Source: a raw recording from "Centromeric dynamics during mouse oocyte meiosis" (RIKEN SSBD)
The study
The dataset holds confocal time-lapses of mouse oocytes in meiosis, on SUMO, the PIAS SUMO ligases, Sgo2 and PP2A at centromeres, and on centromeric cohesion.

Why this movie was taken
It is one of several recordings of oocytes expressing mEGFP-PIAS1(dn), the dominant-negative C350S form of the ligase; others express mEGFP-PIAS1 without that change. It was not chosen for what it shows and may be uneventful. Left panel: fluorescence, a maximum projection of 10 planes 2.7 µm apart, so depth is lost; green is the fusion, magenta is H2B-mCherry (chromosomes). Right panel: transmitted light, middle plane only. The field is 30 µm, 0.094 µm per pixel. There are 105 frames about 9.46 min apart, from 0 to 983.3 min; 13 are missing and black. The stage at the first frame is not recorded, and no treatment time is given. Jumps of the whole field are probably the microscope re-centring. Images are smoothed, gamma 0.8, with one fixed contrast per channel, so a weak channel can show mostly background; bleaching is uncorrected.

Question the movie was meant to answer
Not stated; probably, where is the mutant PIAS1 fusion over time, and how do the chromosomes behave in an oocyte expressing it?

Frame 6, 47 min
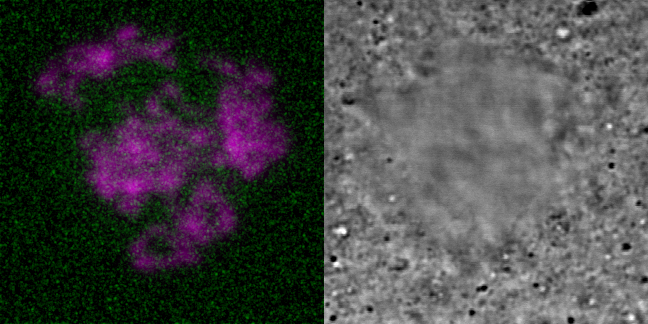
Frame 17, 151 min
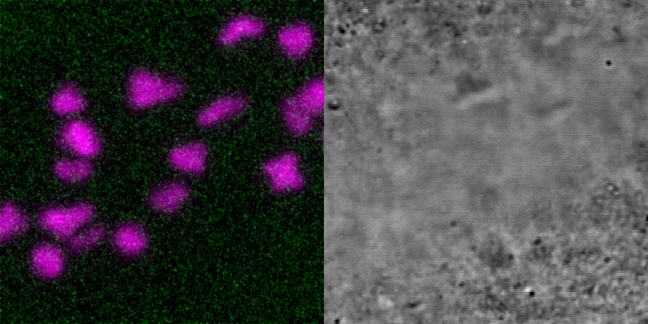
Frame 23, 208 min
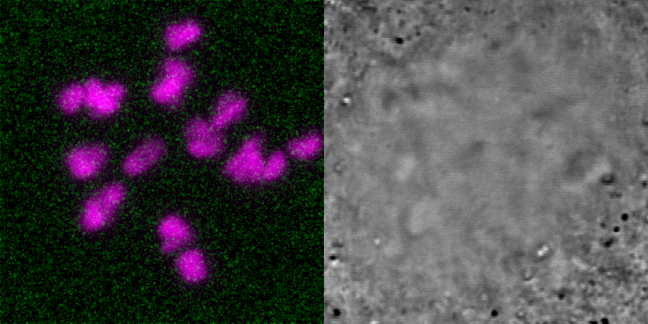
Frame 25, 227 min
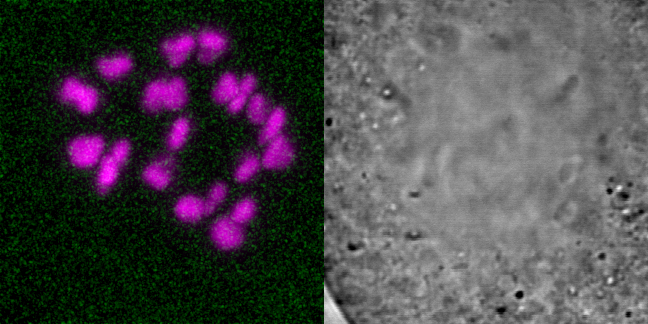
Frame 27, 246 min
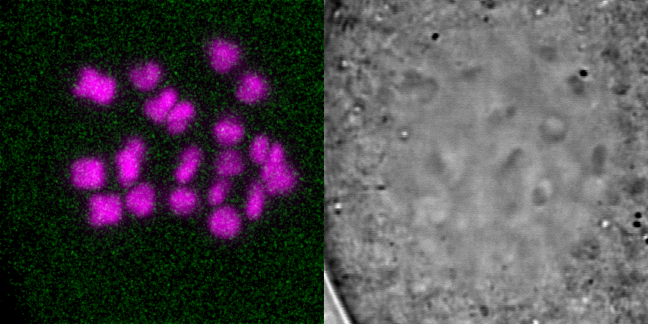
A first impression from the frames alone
Anaphase I comes early in mutant oocytes compared with oocytes expressing active PIAS1. The envelope breaks down by 47 min and homologues separate by 454 min, about 405 min later. The earlier comparison gives about 425-450 min in two other mutant oocytes and about 520-590 min in three with unmutated PIAS1, two of which drag chromosomes between the separating sets. The ranges do not overlap. Excess active ligase could delay and disturb anaphase, or the mutant could weaken the checkpoint and hasten it. Six oocytes without a no-fusion control cannot say which.

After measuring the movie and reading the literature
Mutant-PIAS1 timing advantage fails in a fourth egg
Three of four mouse eggs carrying a disabled PIAS1 separated their chromosomes about two hours sooner than two eggs carrying active PIAS1, but the fourth never divided while filmed, and with no eggs lacking both proteins the cause of the gap cannot be told.

What would decide the cause could not be tested: there are no oocytes without a fusion, no matched expression and no checkpoint assay. What could be tested, the fourth mutant oocyte, came out against the claim.

The claim is that oocytes carrying dead PIAS1 reach anaphase I earlier than those carrying active PIAS1, with no overlap. In the main oocyte the nucleus disappears between frames 5 and 6 and homologues part between frames 48 and 49, giving 407 min (397-416). Two further mutants take 425 and about 454 min; two active-PIAS1 oocytes take 577 and 539 min. So 3 of 4 mutants precede 2 of 2 active oocytes, and the first reader's timings are right. Trailing chromosomes appear in 1 of 2 active oocytes.

The fourth mutant, L30, does not fit. Its nucleus breaks down at frame 9, its chromosomes stay clumped until about frame 30, then form stretched bivalents largely in a plate, and no anaphase follows by frame 105, more than 908 min later. The mutant range, 407 to over 908 min, spans the active one. Even without L30, rank p is no lower than 0.20, or 0.10 with an unopened third active value; with it, 0.53 or 0.40. L30 may be unhealthy, but nothing in the record permits excluding it.

Is the mutant early? Untreated mouse oocytes enter anaphase 7-9 h (420-540 min) after breakdown. Two of three dividing mutants fall inside and one, at 407 min, just below; one active oocyte is just inside and one past. This loose benchmark does not say which group is abnormal. Chromosome spread hints at earlier congression in two mutants, which favours the first reader, but plate tilt confounds it. Published losses of PIASgamma, APC4 SUMO sites or yeast ligases delay anaphase, against haste from a dead ligase. A delay by active ligase is possible, but the active fusion is dim in early prometaphase, and constructs sit in separate position blocks, so batch may be confounded (inference).

Projection and missing frames shift events by a frame or two, not by 85-170 min. Choice of movies did create the non-overlap.

The probable source, Ding et al. 2018, was not found in PubMed Central and was not read; it may plot timing. The nearest paper opened is PMC1762334, with the opposite direction in mitosis.

Conclusion: individual timings are real; the clean separation by construct is not; the interpretation is not supported. A delay by active PIAS1 remains possible, and needs H2B-only oocytes with matched expression.

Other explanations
1. Mutant PIAS1 weakens the checkpoint and hastens anaphase (about 0.07). For: 3 of 4 mutants divide before both active oocytes; L28 lies below the benchmark; short-axis spread suggests L29 and L20 congress earlier. Against: 1 of 4 stalls; chromosomes are largely congressed before anaphase; loss of SUMO ligase or of APC4 SUMOylation delays anaphase in human cells and yeast. Untested: no checkpoint assay.
2. Extra active PIAS1 delays anaphase (about 0.25). For: 2 of 2 active oocytes later than the 3 dividing mutants; trailing in 1 of 2. Against: 1 of 2 segregates cleanly; active fusion is dim in early prometaphase and climbs (off-chromosome signal 0.004 to 0.072 in L11, 0.011 to about 0.12 in L16, display units); SUMO fused to APC4 changed no timing in HeLa. Untested: no control.
3. Plain variation, batch, position or expression (about 0.55). Same file date and frame interval, so a different session is unlikely. Position numbers are grouped by construct (L11-17 v L20-30), perhaps separate injection batches (inference). Mutant nuclei are bright and active ones dim before breakdown, but contrast is set per movie, so amounts cannot be compared. Against: complete separation of the five dividing oocytes.
4. Mutant PIAS1 blocks anaphase (about 0.08). For: L30. Against: 3 of 4 divide; L30 broke down later and stayed clumped until about frame 30, so may be unhealthy.
Other: about 0.05.

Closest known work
Nearest: PMC1762334 (opened): PIASgamma-depleted HeLa cells are held in metaphase; same theme (a PIAS ligase and anaphase timing), but opposite direction, another PIAS, mitosis, depletion not a dead mutant.
PMC5884673 (opened): APC4 lacking SUMO sites delays anaphase (about 86 v 23 min from metaphase); SUMO fused to APC4 gives normal timing; human mitosis.
PMC8094117 (opened): yeast siz1 siz2 mutants are delayed in metaphase; SIZ2 excess partly rescues a shugoshin-induced delay.
PMC5612927 (opened): Mps1 inhibition or checkpoint loss in mouse oocytes gives early anaphase I; the mechanism offered for the mutant, without SUMO.
PMC6168559 (opened): normal mouse oocytes, anaphase 7-9 h after breakdown; benchmark only.
PMC12436617 (opened): cites Ding 2018.
PMC12017502 (opened): no timing match found.
PMC8028313, PMC11496499, PMC4616058 (not opened; abstracts or openings only): APC/C SUMOylation structure; Aurora-B SUMO-site mutant and SENP3 loss in mouse oocytes.
Left as new: nothing established; only the untested idea of a delay by excess active PIAS1 in mouse oocytes.

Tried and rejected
Not run: H2B-only comparison, matched expression, destruction reporter, checkpoint inhibition (absent from the dataset); L15 and L17 (movie limit).
Chromosome-cloud spread, to ask if active oocytes congress later: the 60-min median of short-axis spread first falls below 3 um at 240-300 min in L28, 180-240 in L29 and L20, 300-360 in L11 (rising to 3.08 um in the next bin), and not before anaphase in L16. This leans towards the first reader's view, but is not decisive because tilt in a projection, recentring and missing frames change it. For L30 that script used breakdown at frame 5 instead of 9, so its curve is shifted by about 38 min; no number from it is used.
Green level: only within-movie trends are usable because contrast is set per movie.
Projection and excerpting: a maximum projection cannot create the jump from bivalents to separated sets, which also appears with cytokinesis in transmitted light, but a face-on view can hide the first separation by a frame or so. L20 frames 48-52 show this, and its bounds are widest. Missing black frames do not adjoin the breakdown or the last metaphase/first anaphase pair used, except that frame 50 follows it in L28. Ninety-minute gaps are far larger than these errors. Excerpting did matter: only the movies first compared gave non-overlapping ranges.

